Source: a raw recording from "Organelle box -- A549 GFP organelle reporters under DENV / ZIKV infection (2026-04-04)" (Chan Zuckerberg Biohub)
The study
Live A549 human lung adenocarcinoma cells, each well carrying one GFP-tagged organelle marker, were imaged in 3D every 6 h on a spinning-disk confocal, uninfected or infected with Dengue or Zika virus. With this marker there is one well per condition (8 Dengue, 9 Zika, 8 uninfected fields); fields of one well may overlap and are not independent replicates.

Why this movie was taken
It is one of a collection comparing organelles across the three conditions, and was not chosen for what it shows. Left: GFP-tagged NCLN, an endoplasmic reticulum marker, as a maximum projection that may not span the whole cell depth, reduced in size, gamma 0.7, fixed contrast; the brightest parts can saturate. Right: label-free phase, one plane, reconstructed from brightfield. There are only 5 frames, at 0, 6, 12, 18 and 24 h after the first; filming began a few hours after virus was added, dose not given. Scale 0.352 µm per pixel. No channel reports which cells are infected. Cells can move, divide or detach unseen between frames. Bleaching, drift and focus are uncorrected.

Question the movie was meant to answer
What, if anything, happens to the ER marker's distribution and brightness, and to the cells' shape and number, over 24 h in a Dengue-infected well?

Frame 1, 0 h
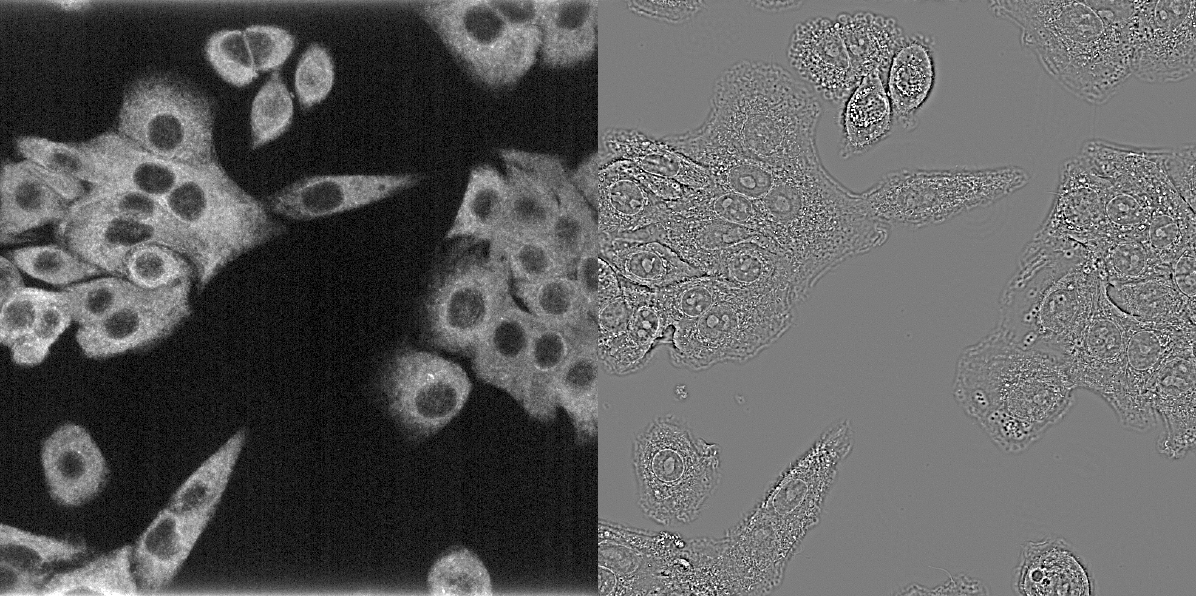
These A549 lung carcinoma cells carry GFP on nicalin (NCLN), an ER membrane protein that, with NOMO and TMEM147, helps the Sec61 translocon insert proteins that cross the membrane several times. The ER is also where Dengue works: in other studies, its RNA is translated there into a polyprotein threaded through the membrane, viral proteins remodel ER near the nucleus into replication vesicles, and new virions bud into the lumen. The experiment asks whether that takeover visibly redistributes the marker or harms the cells.

At this first time point, a few hours after virus was added, the ER looks largely ordinary. NCLN fills the cytoplasm, spares the nuclei, outlines some of them where the ER continues into the nuclear envelope, and fades toward the thin spread margins. The cells form flat, adherent islands, with a spindle-shaped cell stretching from the large left-hand one, and phase shows intact nuclei and nucleoli. Two small, compact cells have ER signal over their nuclei, probably because they are thicker and the projection stacks their ER. A neighbouring close-set pair could be recent daughters. One cell beside the right-hand island has a few bright NCLN spots next to its nucleus and vacuole-like bodies in phase, but either could arise without virus, and nothing here identifies infected cells.

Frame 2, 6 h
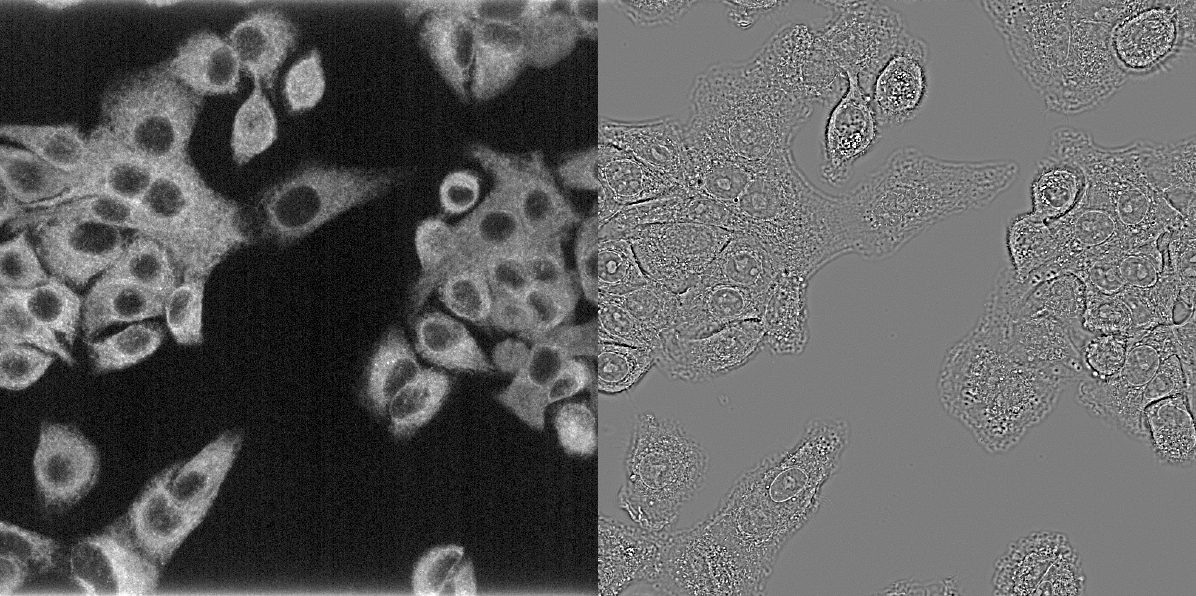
The cells are mostly spreading, moving and dividing, and NCLN shows no field-wide ER rearrangement. In the upper right-hand group, one cell has rounded into a smooth oval about 20 µm across, still held by retraction fibres, and its NCLN shows no nuclear hole, which fits a cell in mitosis with its nuclear envelope open. The close-set pair noted earlier has moved apart and flattened, its margin meeting the large island in phase, as daughters respreading after division would. The spindle-shaped cell has broadened against the island; its ER is dimmer but covers more area, so the same membrane is probably spread through a thinner cell rather than NCLN being lost.

The cell with bright NCLN spots seems to have been replaced by two closely apposed cells, one still carrying spots, and the lone cell at the lower edge now shows two halves. Division between frames is the likeliest explanation, though migration cannot be excluded. On the right-hand island, a smaller rounded cell, about 15 µm across, holds bright ER around a dark centre and abuts a bulging neighbour; it could be rounding up, partly detached, or one of two new daughters. The two compact cells remain thick and intact.

Below the lower pair, one cell already has NCLN massed on one side of a large nucleus. A single lopsided cell could be polarised or unevenly thick, so nothing here separates an early or sparse infection from no infection.

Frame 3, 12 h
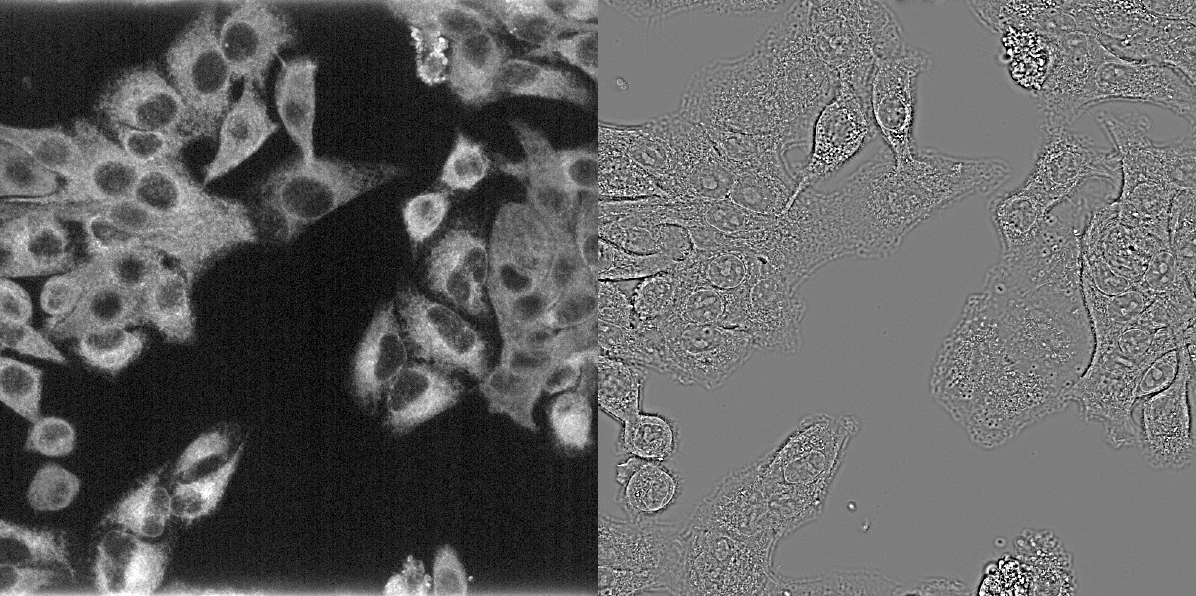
The cells are still dividing and spreading, but two are now breaking down. Where the smooth oval cell was in the upper right-hand group, only flat cells with nucleoli remain, consistent with completed mitosis. At the right-hand island, two small cells joined by a thin bridge lie near the earlier rounded cell. Each is about as wide as that cell was, so they may be that cell and its bulging neighbour, perhaps sisters, rather than its own two daughters. A rounded pair likewise replaces the single cell near the left edge, probably its daughters. The two compact cells have elongated and flattened, exposing their nuclei and supporting the view that thickness had hidden them.

At the upper and lower edges, two cells have become shrunken clusters of coarse granules in phase, with NCLN in bright beads, as if their ER had fragmented and condensed. The lower one is one half of the probable daughter pair; its partner is still spread beside it. This resembles apoptosis, but Dengue killing cannot be told from ordinary death in culture.

In several living cells, NCLN is now denser on one side of the nucleus, notably in the lower group and in the once-spotted sisters, whose ER lies away from their shared border. This could be early ER remodelling; in other work, flaviviruses including Dengue gather ER beside the nucleus (PMC10754076). Polarised migration, recent division or uneven thickness would look similar, and most neighbours keep an even ER.

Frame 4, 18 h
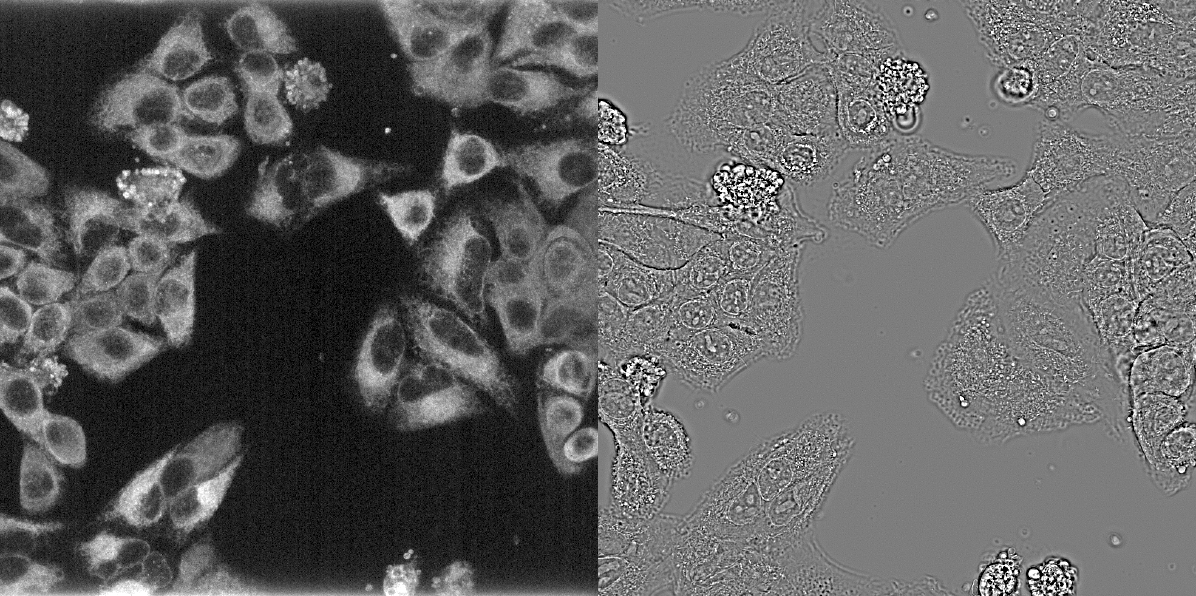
Cell death is now spreading while many cells survive. Beaded, granular bodies have appeared at four new places, beside the upper group, on the large island and twice near the left edge. At the lower edge the second of the probable daughters has died too, beside its partner's remains. NCLN in these bodies sits in bright beads, as if blebbing cells had packaged ER fragments. Some may be corpses that drifted in, since the earlier upper one has left only a small refractile remnant.

The corpse on the large island lies where a nucleus of its broad leading sheet lay 6 h earlier, and that sheet is gone, so probably a sheet cell died there and its attachment to the central cell was lost. Smaller, more distinct cells remain beneath, through retraction, rearrangement or division. The rounded left-edge pair is respreading, which supports division there; the bridged pair has drawn apart in NCLN, though phase shows their margins still touching.

NCLN remains lopsided in the lower group and the once-spotted sisters, so that pattern is not momentary. The central cell's ER is now massed at two opposite ends, flanking two dark areas that look like nuclei, where one nucleus lay before. Division would leave ER on the far sides of two sister nuclei; late Dengue remodelling or stress could also do it. The deaths fit infection but do not prove it.

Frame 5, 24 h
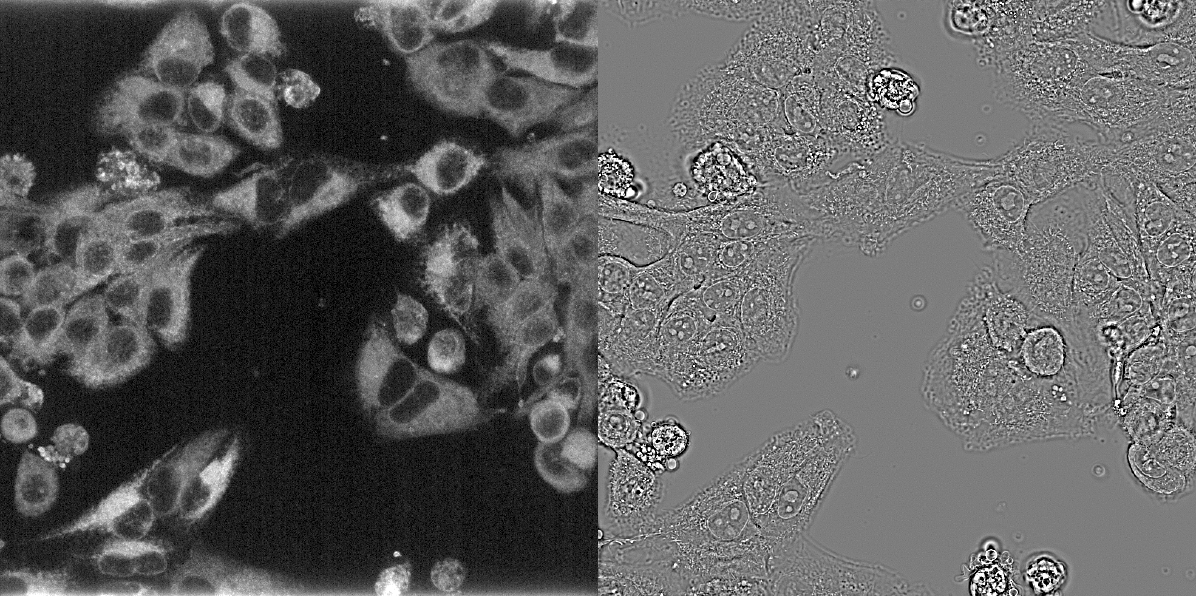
The survivors are still spreading and joining up while death continues, and by the last frame NCLN has not collapsed across the field. The large island's cells have flattened and send tapered processes toward the central cell, with ER drawn into parallel strands along them; phase shows the gap between them closing. The corpses persist, the one beside the upper group shrunken.

Of the left-edge pair, one cell stays spread with an intact nucleus, while a round, granular body among bright NCLN beads has replaced the other, which is probably dying; a smooth cell rounded up beside them may have come from the island's edge. On the lower right, two compact cells lie where the third, elongated cell of that cluster was, probably its daughters.

The ER layout now goes two ways. The lower group keeps dense NCLN blocks against its nuclei, the central cell's is packed into wedges flanking two dark ovals, probably nuclei, and an upper-group cell has a dense juxtanuclear patch. At the edge of the right-hand island, one cell's ER has drawn into a dense patch with a ragged fringe. The once-spotted sisters have instead lost their lopsidedness: their ER is even again, around two nuclei lying back to back. One-sided ER can therefore be reversible, as expected of shape or polarity after division, while the persistent blocks remain candidates for Dengue-driven remodelling. Only a viral stain could separate these cell by cell.

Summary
Nicalin (NCLN) sits in the ER membrane, where it helps the translocon insert multi-pass proteins. Dengue depends on the same membrane, so ER layout might betray infection.

At 0 h NCLN filled the cytoplasm of flat, adherent A549 islands and spared the nuclei. By 6 h cells had spread and moved, one cell was rounded as in mitosis, and close pairs had appeared that were probably daughters. A small bridged pair seen at 12 h may also be sisters, but its origin is unclear.

Death was visible from 12 h, when two cells had become granular clusters with NCLN in bright beads. By 18 h more such bodies lay beside and on the islands, both probable daughters at the lower edge had died, and the large island had lost its leading sheet under a corpse. At 24 h several corpses persisted and one of the left-edge pair was breaking down. Survivors meanwhile filled out the islands and closed the gap to the central cell.

One cell had NCLN massed beside its nucleus by 6 h and several did from 12 h, most persistently the lower group. Two sister cells became lopsided and then evened out by 24 h. Most cells kept an even ER.

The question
The movie answers partly. NCLN shows no field-wide collapse. Its median level in cells fell by about a fifth over 24 h, against about a tenth in three uninfected fields and about 5% in two other Dengue fields, so there is no consistent Dengue effect on brightness; bleaching, thickness and focus were not corrected. Redistribution is local: the share of living cell area with dense NCLN (over 1.8 times the median) rose from under 1% to about 4%. It also ended higher in the two other Dengue fields, but fell in all three uninfected ones.

Cell-covered area rose from 40% to 47% by 12 h, then stalled, whereas the uninfected fields went from 31–34% to 52–57% with few or no granular corpses. Nuclei still seem more numerous here at 24 h than at 0 h, but migration prevents a true count of births and losses. Excess death, stalled growth and denser ER therefore accompany the Dengue well. With one well per condition and infected cells unmarked, they cannot be firmly attributed to the virus, still less cell by cell.

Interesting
1. Dense NCLN persists in adjacent lower-group cells to 24 h, yet fades in the lower-right sisters. In other work, flaviviruses, Dengue included, concentrate ER beside the nucleus, for Zika mainly from about 16 h after infection (PMC10754076), so the lower group could be a focus of infection. But one uninfected field also holds a few one-sided cells, including a pair lying where a mitotic cell had been 6 h before, so division and shape can mimic it. The pattern is fairly certain, its cause is not. Staining for double-stranded RNA and NS3, in 3D stacks with uninfected wells, would test this.

2. The central cell shows one nucleus through 12 h, then two dark ovals within one apparent outline at 18 and 24 h. This could mean failed cytokinesis, fusion, or daughters with an unseen boundary. The two adjoining nuclei at the lower right belong to cells that were clearly separate at 12 and 18 h, so there only fusion or a hidden boundary is likely. Confidence is low to moderate. DNA and plasma-membrane labels at 10-minute intervals would decide.

3. Corpses keep bright NCLN beads for hours, some beside living cells, without obvious engulfment. Apoptotic fragments may be retaining intact ER membrane, though GFP can outlast its surroundings. Persistence is fairly clear, the mechanism uncertain. Caspase-3/7, annexin V and a membrane-impermeant dye, with a caspase inhibitor, would test it.

